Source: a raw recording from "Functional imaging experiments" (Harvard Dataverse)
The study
Two-photon imaging of one mushroom body output neuron type (MBON03, MBON04 or MBON22) in 27 tethered flies, each recorded in five 5-minute trials: alone, before, during, and 1 h and 2 h after a second fly entered the arena. The collection allows activity to be compared across social situations and housing histories.

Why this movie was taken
It is epoch 1 of 5, the control trial, 10 min after mounting. The adult female is head-fixed on an air-supported ball and group-housed (inferred from "gro"). There is no timed stimulus; walking is not shown. MBON03 (beta'2mp) neurites express GCaMP6s and tdTomato. Top, green: GCaMP6s. Middle: GCaMP6s dF/F, black (0 or less) through purple and orange to pale yellow (2 or more); F0 is each pixel's 20th percentile in this movie, with dim pixels damped. Bottom, magenta: tdTomato, calcium-insensitive. Single plane, 0.311 µm/pixel, orientation unknown; 300 frames 1.00 s apart, each the mean of 8 raw frames, rigidly aligned and smoothed. Edges exposed by alignment are filled by reflection. Focal drift, deformation and bleaching are uncorrected, so changes shared with tdTomato may not be calcium. The authors excluded the first minute because of possible scan-onset effects.

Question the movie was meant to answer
Does the GCaMP6s signal in MBON03 neurites change over five minutes while the fly is alone, and if so when, where, and independently of tdTomato?

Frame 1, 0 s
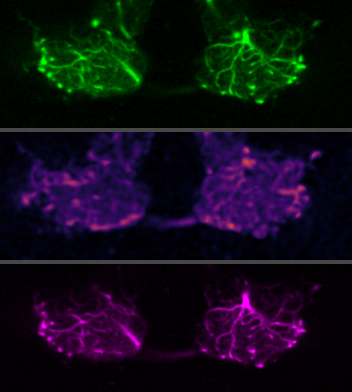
MBON03 is an output neuron of the mushroom body. In other work, one such glutamatergic neuron per hemisphere collects cholinergic input from Kenyon cells in the β'2mp compartments, where dopamine neurons adjust those synapses, and carries the result to protocerebral areas that bias approach and avoidance. Here two arbors flank the midline, each with thick branches dividing into fine, varicose neurites, and a faint process bridges them, probably a commissural neurite. Which branches are dendrites and which are axon cannot be settled from this single plane.

GCaMP6s brightens when calcium enters through voltage-gated channels or receptors, so it reports activity indirectly and slowly; tdTomato reports where the neurite lies. With no partner or timed stimulus, this trial probes spontaneous activity, including any tied to unseen walking or internal state.

The neurites now sit moderately above their own low baseline on both sides, with higher patches along the arbor margins, at the thick branch point of one arbor, and in part of the bridge. Calcium may therefore be somewhat raised, but one frame cannot show a rise. Scan onset, later bleaching or slight focus differences could give the same elevation, and the sharp rims could reflect displacement. Whether tdTomato stays steady as GCaMP6s changes will be the test.

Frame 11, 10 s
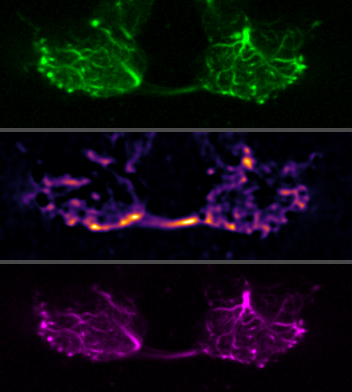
MBON03's GCaMP6s falls in both arbors while the neurites hold still, before the brain shifts through the focal plane at 10 s. After a brief climb over the first two seconds, whole-arbor GCaMP6s drops by about 12% on each side from 2 to 9 s. The branching pattern hardly changes and tdTomato loses only 2-5%, so neither movement nor tdTomato bleaching accounts for it. Calcium could be settling, but an effect of scan onset on GCaMP6s is at least as likely in these seconds.

Then, within about two seconds, the commissural neurite brightens strongly, but tdTomato nearly doubles along the same process. Both reporters also gain an upper branch in one arbor and lose or blur looping branches in the other. Calcium cannot relocate branches or brighten tdTomato, so tissue movement fits better, perhaps from walking, proboscis or other muscle activity, none of it visible here. The average GCaMP6s of each arbor does not rise with it.

The commissure and arbor rims that were highest at the start are the places that jump now, which strengthens the displacement reading of those early patches.

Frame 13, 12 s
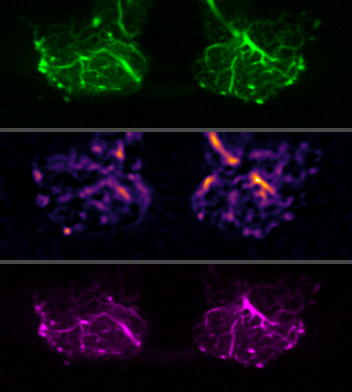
The brain has moved again, and MBON03's commissural neurite has left the focal plane rather than fallen silent. GCaMP6s and tdTomato fade along it together and nearly vanish within two seconds, whereas a calcium decline would leave tdTomato in place. The averaged image midway shows the outgoing and incoming branches together, each weakened, so the tissue probably jumped within that second. This weakens any reading of the bright bridge as a burst of activity.

In both arbors a different set of branches comes into focus, including the oblique trunk and looping neurites of one arbor, in both reporters. Their high dF/F is expected where a neurite occupies a usually dim pixel.

The thick processes entering the arbors from above are the exception: they are clear in GCaMP6s but barely present in tdTomato. They could carry raised calcium, but since they appear with the shift, a different ratio of the two reporters there is equally plausible. Their later behaviour in a stable plane would help decide.

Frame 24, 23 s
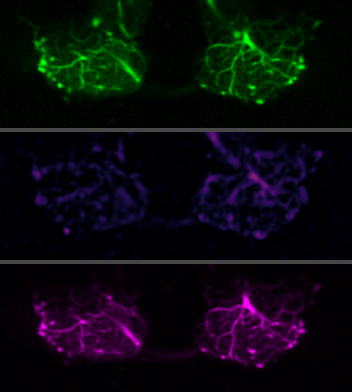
MBON03's calcium probably falls on both sides near the end of this interval, beneath branches that keep sliding in and out of the focal plane. The displaced view holds until about 16 s, relaxes by 18-19 s, returns more extreme at 20-21 s and is largely undone by 23 s. Each time, the same patches of GCaMP6s dF/F reappear and fade, including the oblique trunk and a looping margin branch, and by 23 s the commissural neurite faintly returns in both reporters. Such reversible rearrangement suggests intermittent body movement, perhaps by muscles of the proboscis or legs, although none is visible.

The better comparison is 17 with 22 s, when tdTomato shows nearly the same layout. Whole-arbor GCaMP6s is 9% lower in one arbor and 12% lower in the other by 22 s, while tdTomato falls only 2-3%. A shared drop in Kenyon cell drive could do this; the tail of a scan-onset effect is the main alternative.

The processes entering from above brighten and dim in step with the shifts, and their faint tdTomato does the same in proportion. Focus therefore explains their changes better than local calcium does.

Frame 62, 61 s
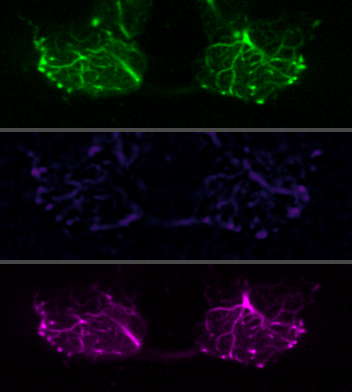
MBON03 on both sides probably goes through a calcium fluctuation here, ending in a clear fall. The brain spends most of this interval in the displaced view, with the commissural neurite faint while the entering process, oblique trunk and margin loop stand out. By 59-61 s these have faded and the commissure has returned in GCaMP6s and tdTomato, as expected if the brain has moved back toward its starting position.

The first part is ambiguous. Both arbors are raised at 24-28 s, the branch-point arbor dips near 32 s while the opposite one stays up, and both peak by 38 s. The dip at 41-42 s comes with a 5-7% loss of tdTomato, so movement explains part of it.

The later fall is more convincing. Both arbors are high at 51-52 s; by 56 s, in nearly the same tdTomato layout, whole-arbor GCaMP6s has lost about 10% on each side and tdTomato 1-5%. By 60 s the loss is 17-19%, with tdTomato still down only 5%. Shared Kenyon cell input, dopaminergic modulation or unseen behaviour could drive this. The low final state shows no sustained activation as the excluded first minute ends.

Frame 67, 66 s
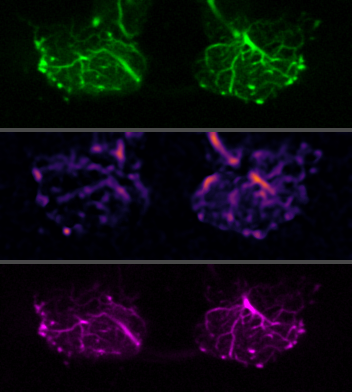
One MBON03 arbor probably undergoes a genuine calcium rise here, the clearest candidate so far. From 62 to 64 s, GCaMP6s dF/F climbs gradually through the thick branches and fine neurites of the arbor with the prominent branch point, while its layout and tdTomato look nearly unchanged and the opposite arbor stays low or slips lower. Scan onset or a shared focal shift would not readily explain such a one-sided, diffuse rise. Stronger Kenyon cell input or dopaminergic modulation on that side could, though a slight tilt of the brain remains possible.

At 65-66 s the brain moves again: the commissural neurite fades in both reporters as the oblique trunk, margin loop and entering processes reappear. The intense patches therefore mix displacement with any calcium change. The diffuse elevation persists between them, suggesting calcium has stayed raised. The rise precedes the obvious shift by one to two seconds, so both might accompany one unseen behaviour, but that is a guess.

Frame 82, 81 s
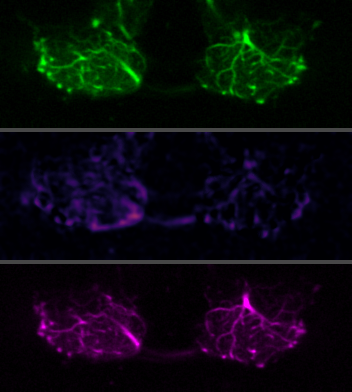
The one-sided calcium elevation in MBON03 probably lasts about ten seconds, then subsides as the opposite arbor rises. At 73-75 s the brain has partly returned toward its starting position: the entering process, oblique trunk and margin loop lose their intense dF/F. Yet fine neurites throughout the branch-point arbor remain diffusely raised, while the opposite arbor is very low. This separation from displacement strengthens the earlier calcium reading.

Between 74 and 78 s the relation reverses. The displaced patches return more strongly than before, but whole-arbor GCaMP6s eases in the branch-point arbor and climbs by nearly a fifth in the opposite one, while tdTomato on that side changes by about 1%.

By 80-81 s that displacement is undone, and the opposite arbor is broadly raised with the branch-point arbor low. At 80 s the layout is close to that of 73 s, yet GCaMP6s on the opposite side is still 18% higher, so a return to the same plane does not explain it. Its brightest margin is less convincing, because the adjoining commissural neurite returns in both reporters. Separate inputs to the two hemispheres could make the arbors alternate; a tilt of the brain remains the main competing explanation.

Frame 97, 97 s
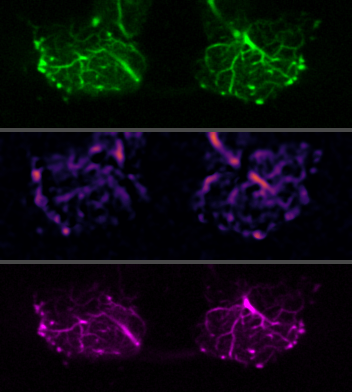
MBON03's raised signal in the arbor opposite the branch point subsides over about five seconds, a plausible but small calcium transient. At 84 s fine neurites there are still diffusely elevated, and the branch-point arbor has risen too; both are lower by 86-88 s, with little matching change in tdTomato. Because the two sides were briefly raised together, the alternation suggested earlier now looks doubtful; partly shared input, or a common focal change, fits as well.

The brain then moves back and forth. The entering processes, oblique trunk and margin patches flare at 91 s, weaken by 95 s and return more strongly at 97 s, while the commissural neurite nearly disappears. At 91 s the branch-point arbor stays dark between these patches, but at 97 s its fine neurites are also elevated. This could be a second calcium rise accompanying movement. However, tdTomato also shows the trunk and outer loops more displaced than at 91 s, so a deeper focal shift could explain much of it.

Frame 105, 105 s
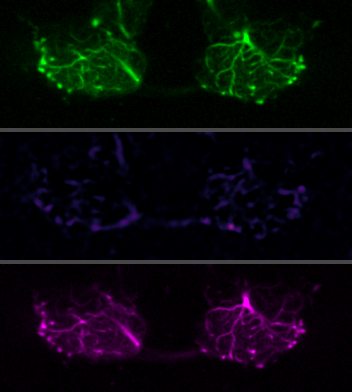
MBON03 probably ends a brief calcium rise here, although an abrupt movement supplies most of the first drop. At 98 s fine neurites of the branch-point arbor are still broadly elevated. By 99-100 s that signal has collapsed, but tdTomato has also lost 8-13% in the two arbors and is blurred, so motion within those seconds accounts for most of the fall on both sides.

The better comparison is 102-103 s. tdTomato has largely recovered and the oblique trunk, margin loop and entering process have partly returned, yet the fine neurites between them stay lower than at 98 s. Whole-arbor GCaMP6s remains about 10% down in the branch-point arbor, with tdTomato 4% down. This favours a calcium contribution to the 97-98 s peak, decaying over a few seconds, although a smaller displacement at 102-103 s could produce part of the difference.

From 104 s the displaced branches fade and the commissural neurite reappears in both reporters. Its modest dF/F, continuing along the adjoining margin of the opposite arbor, therefore mainly marks returning focus. Both arbors finish low, with no sustained activation.

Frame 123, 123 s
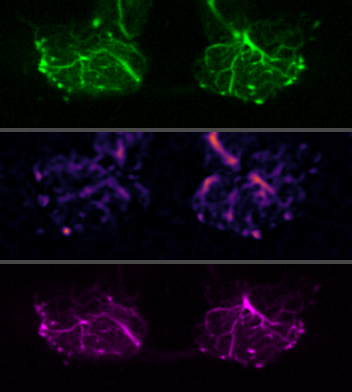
MBON03 probably begins a calcium rise in both arbors here, the branch-point arbor leading by about a second, on top of renewed brain movement. The brain shifts to the displaced view by 107-108 s, relaxes by 114 s, when both arbors are low, and is displaced again at 117 s. The oblique trunk, margin loop and entering processes follow these shifts, while the commissural neurite does the reverse.

The useful comparison is 117 s with 123 s. tdTomato shows nearly the same branch layout, yet the fine neurites of the branch-point arbor are dark between patches at 117 s and broadly raised at 123 s: GCaMP6s there is 15% higher and tdTomato 2% higher.

The opposite arbor has its own course. It rises briefly at 117-118 s, sinks by 120-122 s, and by 123 s has climbed about 8% again while its tdTomato stays flat. Its bright marginal varicosity, faint in tdTomato too, follows displacement and is better explained by focus. Near-simultaneous rises favour input shared by the two hemispheres, perhaps from Kenyon cells, whereas the earlier rise on one side alone suggests the sharing is partial. A slight tilt could still contribute.

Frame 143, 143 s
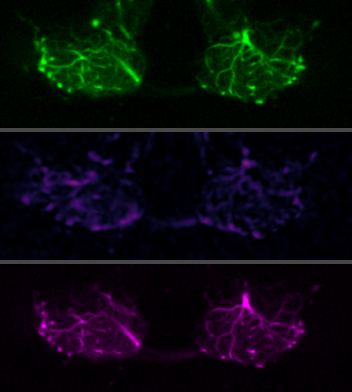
MBON03 on both sides probably goes through a shared fall and rise in calcium here, the clearest bilateral fluctuation so far. The brain stays displaced at 126 s, with the entering processes, oblique trunk and margin loop at their most intense, then partly relaxes by 130 s, when both arbors are diffusely raised.

From 130 to 136 s the entering process and margin loop keep a similar moderate dF/F and the tdTomato layout is nearly identical, yet fine neurites in both arbors go almost dark: whole-arbor GCaMP6s falls 11-14% while tdTomato falls 1-3%. By 140 s they are broadly raised again, by 11-15% with tdTomato up 1%. A small focal change could contribute, but common Kenyon cell input, dopaminergic modulation or unseen behaviour fits better.

By 143 s the brain has moved back: the displaced patches fade and the commissural neurite returns in both reporters. Both arbors remain modestly raised, unlike the low state at 114 s, so calcium may still be elevated; the margin beside the commissure is less trustworthy.

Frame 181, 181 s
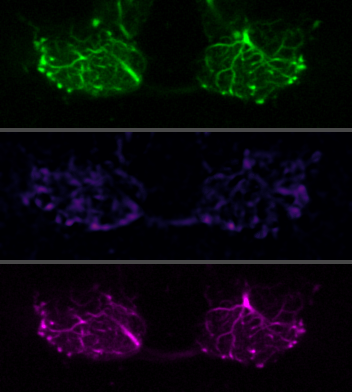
MBON03 probably shows repeated calcium fluctuations in both arbors here, with peaks near 155 and 171 s, while brain movement produces the brightest patches. By 149-151 s both arbors have gone almost dark. By 155 s both are broadly raised, whole-arbor GCaMP6s having gained 18% against 4-5% for tdTomato. The entering processes flare too, so a shift accompanies the rise.

At 159 s the tissue lurches, and both reporters dim and blur for about a second. By 161-162 s the commissural neurite is sharp, and dF/F is intense along the adjoining margin, the branch point and the outer varicosities, with much of the opposite interior dark. Such edge-like patches mark position, and they weaken by 168 s.

From 168 to 171 s both arbors rise together, GCaMP6s by 14-17% and tdTomato by 3-5%, filling the fine neurites on each side; by 175 s most of this has gone, with the commissure still in focus. Shared Kenyon cell drive or unseen behaviour fits a rise and fall of about seven seconds. Near 177 s both arbors brighten again as the commissure fades, and by 181 s diffuse dF/F occupies both, so that last change could be refocusing.

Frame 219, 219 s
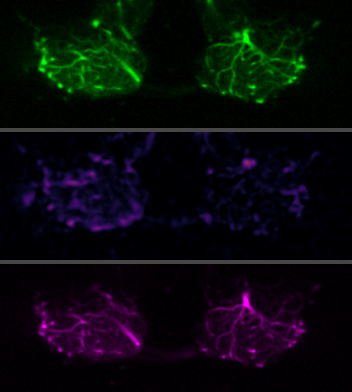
MBON03 probably goes through a series of calcium rises and falls in both arbors here, among the clearest of the trial, while the brain keeps shifting. Whole-arbor GCaMP6s is lowest near 190-191 s, peaks at 196-198 s, dips at 200-201 s, peaks again at 206-208 s and is lowest at 213-214 s. Most of these swings are 9-17% on each side, against 1-5% for tdTomato.

Focus does not follow the same course. The commissural neurite is strong at 190, 197, 200 and 213 s, so its own dF/F and that of the adjoining margin mainly track position. At 197 and 213 s it is equally sharp and tdTomato shows nearly the same layout, yet by 213 s GCaMP6s has dropped 11% in the opposite arbor and 17% in the branch-point arbor. The rise at 206 s is less clean, because the commissure fades as both arbors fill.

At 218-219 s only the opposite arbor is clearly raised. Kenyon cell input or unseen behaviour shared by the two sides could drive the common swings, with some side-specific input or modulation at the end, although tilt remains possible there. Each rise lasts only seconds, so neither side shows sustained activation.

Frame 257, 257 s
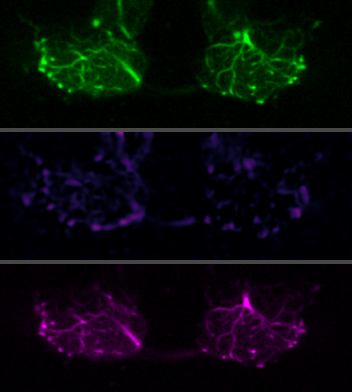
MBON03's branch-point arbor probably has a calcium rise of its own near 233 s, and both arbors then fall and recover around 242 s, while the brain swings between its two displaced positions. At 232-236 and 247-251 s the commissural neurite sharpens in both reporters and the adjoining margins flare, whereas at 238 s it fades and the entering process and oblique trunk stand out. These are the strongest signals, and focus explains them. At 227-229 s the branch-point arbor dims in both reporters, also movement.

Fine neurites of the branch-point arbor fill at 232-234 s. Compared with 223 s, in a similar layout, its GCaMP6s is 21% higher with tdTomato unchanged, while the opposite arbor gains only 5%. By 236 s the commissure is sharper still, yet the signal has dropped by 14%, so this view alone does not brighten the arbor. Side-specific input could; tilt is the alternative.

Both arbors are very low by 241-242 s. By 244 s each has regained 13%, with no gain in tdTomato, although the plane shifts in those two seconds. Shared input could contribute. Both are fairly low again by 257 s, with no sustained activation.

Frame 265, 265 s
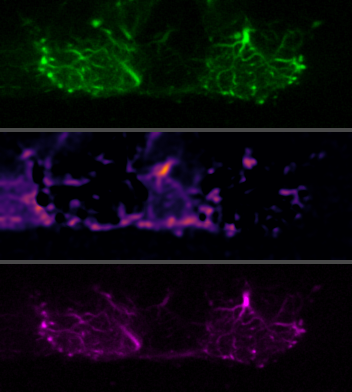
MBON03's branch-point arbor probably has a brief one-sided calcium rise here, both arbors then brighten together for about a second, and a large movement of the brain overrides the reading. At 259-262 s fine neurites of the branch-point arbor become broadly raised while the opposite interior darkens: GCaMP6s is 7-8% above its 257 s level on one side and 5-7% below on the other, with tdTomato down only 1-2%. Side-specific input or modulation could do this, although tilt remains possible. At 263 s the opposite arbor jumps by 13% and the branch-point arbor by 7%, tdTomato by only 2-3%, in a layout close to that of 260 s. Shared calcium entry just before the movement would fit, but one second of signal is little evidence. By 264 s the margins and branch point flare as focus shifts again.

At 265 s a forked branch and diffuse signal appear between the arbors, with more beside the opposite arbor's outer edge, in both reporters. Neurites cannot grow or extend that fast; these are probably displaced copies of the same arbors, averaged within one second of abrupt sideways motion. The original arbors dim in both reporters, so neither the intense dF/F nor the dark interiors report calcium.

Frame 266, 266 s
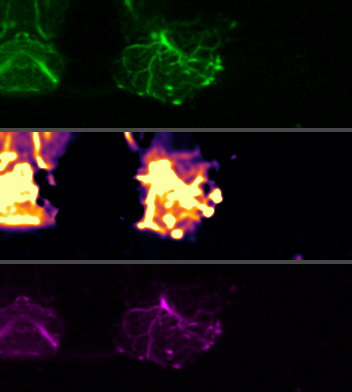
The whole brain, or at least its registered image, has jumped sideways, and MBON03 shows no calcium burst behind the near-maximal dF/F. Both arbors move together by half the distance between them, about 25 µm, keeping their spacing, and tdTomato moves identically. The branch-point arbor now lies where the forked branch appeared at 265 s, confirming that second as an average of two positions. Followed to its new place, this arbor's GCaMP6s and tdTomato are both within a few percent of their values just before the jump.

The intense dF/F comes from neurites lying over the formerly dark gap between the arbors, and the black areas are places they left. The opposite arbor is cut off, so its calcium cannot be read, and its tent-like symmetry is edge reflection, not anatomy.

The plane has changed too: the commissural neurite has almost vanished, and the oblique trunk and loop are sharp in both reporters, resembling the earlier displaced view. A vigorous unseen body movement could cause this, although mount slippage or failed alignment is possible. The entering processes are again clear in GCaMP6s but faint in tdTomato, favouring a position-linked reporter difference over calcium.

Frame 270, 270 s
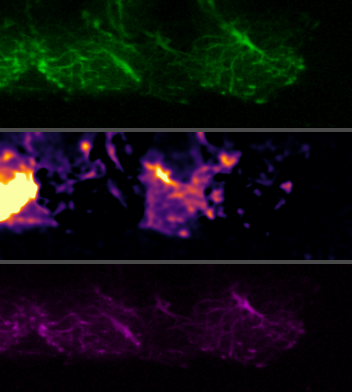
The brain held its sideways displacement until 269 s, then largely returned within a second, so the sudden fall in dF/F does not mean MBON03 went quiet. From 266 to 269 s the branching, GCaMP6s and tdTomato stay almost unchanged, giving no visible calcium transient, although a small one could be missed.

At 270 s the branch-point arbor is back near its former place, but faint displaced branches remain between the arbors in both reporters, as in the 265 s average. The residual dF/F there is probably from the part of that second spent displaced; the very high signal in the opposite arbor's cut-off portion probably combines this with edge reflection.

This return makes permanent mount slippage less likely. Because reflection fills the side toward which the arbors moved, alignment was probably already pulling them back, favouring real movement over purely failed alignment. A strong, held postural effort could produce it, but no behaviour is shown.

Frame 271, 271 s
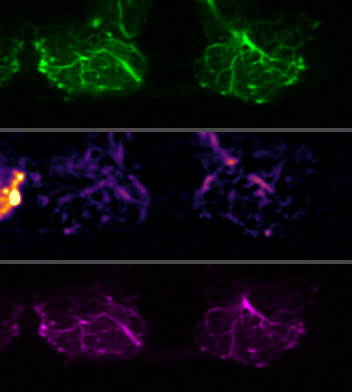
MBON03's arbors have settled back in register after the large displacement, and neither side shows a strong calcium response in its wake. The forked branch and haze between the arbors have vanished from both reporters within a second, supporting the reading of 270 s as an average of two positions. Both arbors sharpen in GCaMP6s and tdTomato together, so their renewed brightness is recovered focus and alignment, not activation.

The entering processes, oblique trunk and margin loop have modest dF/F while the commissural neurite is barely visible, as expected in the earlier displaced plane. Fine neurites between these patches are modestly and diffusely raised on both sides. The branch-point arbor's GCaMP6s is about what it was at 264 s, just before the jump. Any calcium rise that accompanied the movement was therefore small or already over, and some of the earlier elevation may remain.

The intense patch beyond the opposite arbor's outer edge is its mirrored reflection. Because that fill persists, the brain is probably still offset in the raw field, by about 9 µm, with alignment compensating, so the "return" at 270 s was partly correction rather than tissue movement.

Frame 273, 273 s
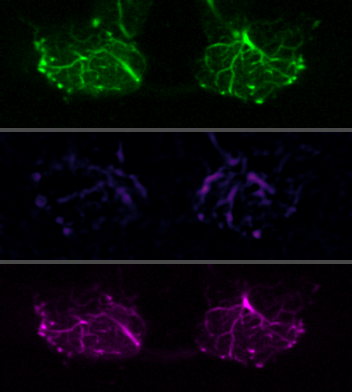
MBON03 probably settles from a small calcium elevation left after the large movement, more clearly in the opposite arbor. From 271 to 273 s, dF/F fades stepwise in both arbors, most clearly in the upper fine neurites of the opposite arbor and in the process entering the branch-point arbor. Whole-arbor GCaMP6s loses roughly 9% on the opposite side but only about 3% on the other, while tdTomato stays about as bright. A decline over one to two seconds is compatible with GCaMP6s clearing, so the fine neurites may be showing the tail of a modest rise, perhaps tied to the unseen movement or begun before it.

Focus still contributes: the descending branch of the branch-point arbor sharpens in both reporters, so its dF/F persists as the rest falls, and the commissural neurite stays faint. The plane is therefore still partly displaced, and a slight refocusing could also explain the fade. The entering process also dims in tdTomato when it dims in GCaMP6s, so it says little about calcium.

The reflected edge vanishes by 272 s while the arbors stay in register, so the brain itself has probably moved back sideways, further weakening permanent mount slippage.

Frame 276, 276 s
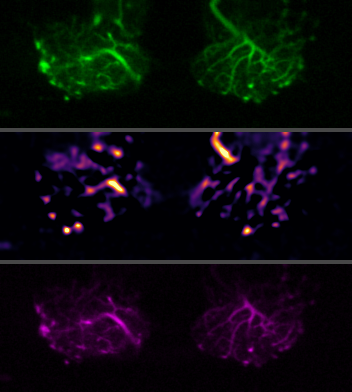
MBON03's small bilateral elevation probably finishes clearing by 275 s, before the brain jumps to another focal plane at 276 s. From 273 to 275 s the tdTomato layout hardly changes, yet dF/F in the opposite arbor falls almost to nothing. This supports the decaying calcium tail proposed at 273 s, although slight refocusing remains possible. The branch-point arbor keeps modest dF/F mainly along its loop and descending branch, the sharply focused parts, so the difference between sides need not be calcium.

Within the next second, both reporters lose the bright core of the branch point and reveal a different set of branches, including an arched trunk in the opposite arbor, while the commissural neurite vanishes. The intense dF/F follows these arrivals, with dark gaps between them, so a general calcium burst is unlikely. The entering process now runs thickly into the branch-point arbor in GCaMP6s but stays very faint in tdTomato. This again favours a position-linked reporter difference, though a local calcium rise cannot be excluded.

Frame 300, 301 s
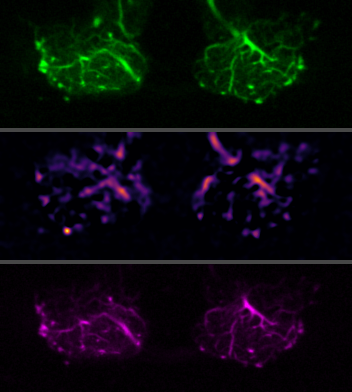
MBON03 probably recovers from a low point on both sides as the trial ends, then fluctuates weakly, seen while the brain stays in a displaced focal plane. Through about 285 s the tissue is still settling: the arched trunk in the opposite arbor gives way to finer branches, and the oblique trunk and margin loop sharpen in both reporters. Whole-arbor GCaMP6s gains about 15% on each side from 277 to 287 s while tdTomato does not brighten. Calcium fits, but the shifting plane makes this rise uncertain.

From 286 s the layout is steadier and the sides part. The branch-point arbor peaks near 289 s, partly with tdTomato, and has eased by about 8% from 298 to 301 s. The opposite arbor stays nearly flat, then rises near 300 s. At 294 s a lurch dims and blurs both reporters for a second.

The entering process changes most, but its faint tdTomato rises and falls with its GCaMP6s in a nearly constant ratio. Focus and an unequal spread of the two reporters therefore explain it better than local calcium.

Shared input or unseen behaviour could cause the broader fluctuation. The remaining patches largely mark displacement, so this trial supports small, transient calcium changes without clear sustained activation.

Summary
In other work, each MBON03 sends its dendrites to β'2mp on the opposite side of the brain, and its main axon to nearby CRE and SMP (PMC4273437). It collects Kenyon cell input adjusted by dopamine; activating a group of glutamatergic MBONs that includes it causes avoidance (PMC4273436). Here two arbors are joined by a probably commissural neurite. With the fly alone, MBON03 probably showed small calcium fluctuations lasting seconds, mostly in both arbors together: whole-arbor GCaMP6s swung by roughly 10-20%, tdTomato usually by under 5%. The best examples are the falls at 17-22 and 52-56 s, the fall and rise at 130-140 s, the peak at 171 s and the swings at 190-214 s. One side rose alone at 62-75 s and near 233 s (branch-point arbor) and at 77-82 s (opposite arbor). Brain movement made the brightest dF/F patches. The commissure was in focus at 0-10 s, often faint until about 140 s, clearer until 264 s and lost after 276 s. From 265 to 270 s a sideways shift moved both reporters together; the branch-point arbor, followed to its new place, was no brighter. The movement's cause is unseen.

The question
Yes, on a scale of seconds; minute-scale change cannot be judged. The largest dF/F changes, at 10-12 s and 265-270 s and in the recurring trunk, margin, commissure and entering-process patches, follow tdTomato and reflect movement. Smaller changes across the fine neurites are largely independent of it. At 130-140 s, and between 197 and 213 s, tdTomato shows nearly the same plane while GCaMP6s differs by 11-17%. Over the trial about a third of the variance in arbor GCaMP6s is shared with tdTomato, so focus and brightness artefacts contribute, and tilt could mimic the one-sided events. Both arbors lost 12% between 2 and 9 s in a steady plane; GCaMP6s also falls relative to tdTomato early in two later trials of this fly, which favours scan onset. tdTomato then faded by about a quarter in one arbor and 40% in the other, so slow trends in their ratio are unreadable. No cause can be assigned.

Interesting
1. The two arbors fluctuate together (correlation about 0.55, with no lag at one-second sampling, even after removing what tdTomato predicts). Each arbor belongs to a different neuron, so common Kenyon cell drive, dopamine or a behavioural state is likely. In other flies, dopamine neurons of the mushroom body follow walking bouts (PMC10168698). Confidence is moderate, because small residual changes in tdTomato are shared by the sides too. Recording walking and proboscis movement together with fast bilateral volumes would test it.

2. Sometimes one side rises alone or the arbors alternate (62-82, 233, 259-262 s). Side-specific input or modulation could do this; confidence is low because of tilt. Volumes with tdTomato correction, then silencing dopamine neurons on one side, would test it.

3. The processes entering from above are clear in GCaMP6s but faint in tdTomato. The ratio stays nearly constant while both brighten and dim, so unequal spread of the reporters, perhaps between axon-bearing neurite and dendrite, is likelier than local calcium. Replacing GCaMP6s with GFP would test it.

